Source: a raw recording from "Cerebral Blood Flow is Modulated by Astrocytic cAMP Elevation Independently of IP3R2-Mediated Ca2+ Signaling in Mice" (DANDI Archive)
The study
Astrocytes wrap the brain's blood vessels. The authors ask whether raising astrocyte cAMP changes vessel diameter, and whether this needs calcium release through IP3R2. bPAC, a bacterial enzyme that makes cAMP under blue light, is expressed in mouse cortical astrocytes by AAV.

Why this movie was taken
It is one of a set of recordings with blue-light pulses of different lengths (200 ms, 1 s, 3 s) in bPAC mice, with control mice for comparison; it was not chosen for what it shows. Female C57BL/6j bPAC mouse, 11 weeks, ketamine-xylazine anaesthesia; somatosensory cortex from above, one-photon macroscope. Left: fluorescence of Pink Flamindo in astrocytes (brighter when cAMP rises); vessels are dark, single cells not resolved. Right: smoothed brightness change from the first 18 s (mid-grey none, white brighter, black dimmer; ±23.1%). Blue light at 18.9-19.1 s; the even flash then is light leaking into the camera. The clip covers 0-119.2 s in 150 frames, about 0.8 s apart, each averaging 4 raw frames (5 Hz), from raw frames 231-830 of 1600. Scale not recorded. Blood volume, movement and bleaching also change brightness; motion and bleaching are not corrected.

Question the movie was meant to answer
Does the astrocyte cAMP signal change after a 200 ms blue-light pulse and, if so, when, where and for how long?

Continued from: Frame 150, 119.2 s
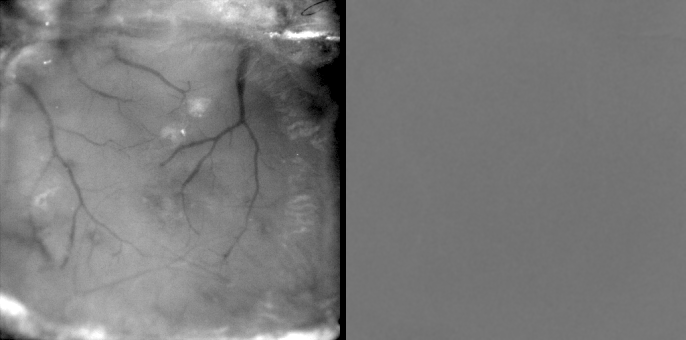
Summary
Cortical astrocytes here carry bPAC, which makes cAMP under blue light, and Pink Flamindo, which brightens as cAMP rises. From 0 to 18.4 s the sensor signal stayed flat, so synthesis and phosphodiesterase breakdown were probably balanced. The pulse came at 18.9-19.1 s. By 20.0 s, with the light off, signal stood about 17% above baseline in the lower-central cortex and 13% in the central cortex. It reached 20-21% in the core by 20.8 s, stayed almost level from 22 to 29 s and peaked near 25-26 s, at about 23% in the core and 14% in the upper cortex, probably because bPAC kept working in the dark. The upper cortex then fell first and was almost at rest by 52 s. The core fell slowly at first and fastest around 48-52 s; after that the fraction lost per second kept growing, so the decline was steeper than a simple exponential. About 2-4% remained at 62.4 s, and the last patches, in the lower-right cortex, were gone by about 84.8 s. Signal rose and faded in place without a travelling wave. The cortex ended about 2% below baseline, as a non-responding control mouse did, and surface vessels showed no clear width change.

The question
Yes, the astrocyte cAMP signal changes. It rises within a second of the pulse, peaks about 6-7 s after it and lasts about a minute. It spans most of the exposed cortex, strongest in the lower-central part and longest in the lower and lower-right part. The frames at 18.4, 20.0, 20.8, 46.4, 62.4 and 84.8 s show this; 19.2 s mixes a few percent of leaked light with an early rise. When, where and how long are answered clearly for the sensor signal. That bPAC-made cAMP is the cause is well supported: growth after the flash and full reversal favour it, one control mouse given a 1 s pulse brightened only during the light, and two other bPAC mice given 200 ms showed smaller rises of similar shape. One control animal is not proof. Clipping blurs the core's peak height, and drift blurs the exact end.

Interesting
1. Tissue with similar peaks cleared at different speeds: the left cortex (about 17% at peak) kept about 4% at 52 s, while the lower-right cortex (about 16%) kept nearly 8%. The same map of early and late regions appeared in this mouse after a 1 s pulse, so it is a stable local property. Slower phosphodiesterase breakdown, more bPAC or deeper light there could explain it; the difference is clear and its cause uncertain. Test with phosphodiesterase inhibitors, graded even light and expression maps.

2. The core's loss quickened before it slowed, and its fractional rate kept rising, from about 2% per second near 34 s to 8% near 50 s and about 15% near 62 s. Lingering bPAC synthesis, phosphodiesterases near capacity or a partly filled sensor could explain the slow start; a 1 s pulse raised the core only to about 29%, which fits partial filling. I am fairly sure of the shape until about 60 s; later, drift matters. Test with shorter pulses, a lower-affinity sensor and a blood-volume reference.

3. Two small patches in the upper cortex, already bright at rest, gained proportionally less at 20.8 s (about 9% and 11%, against 12-13% around them). They could be cells with high resting cAMP, or simply sensor-free bright tissue or reflection, which I think likelier. Two-photon imaging and histology would tell.

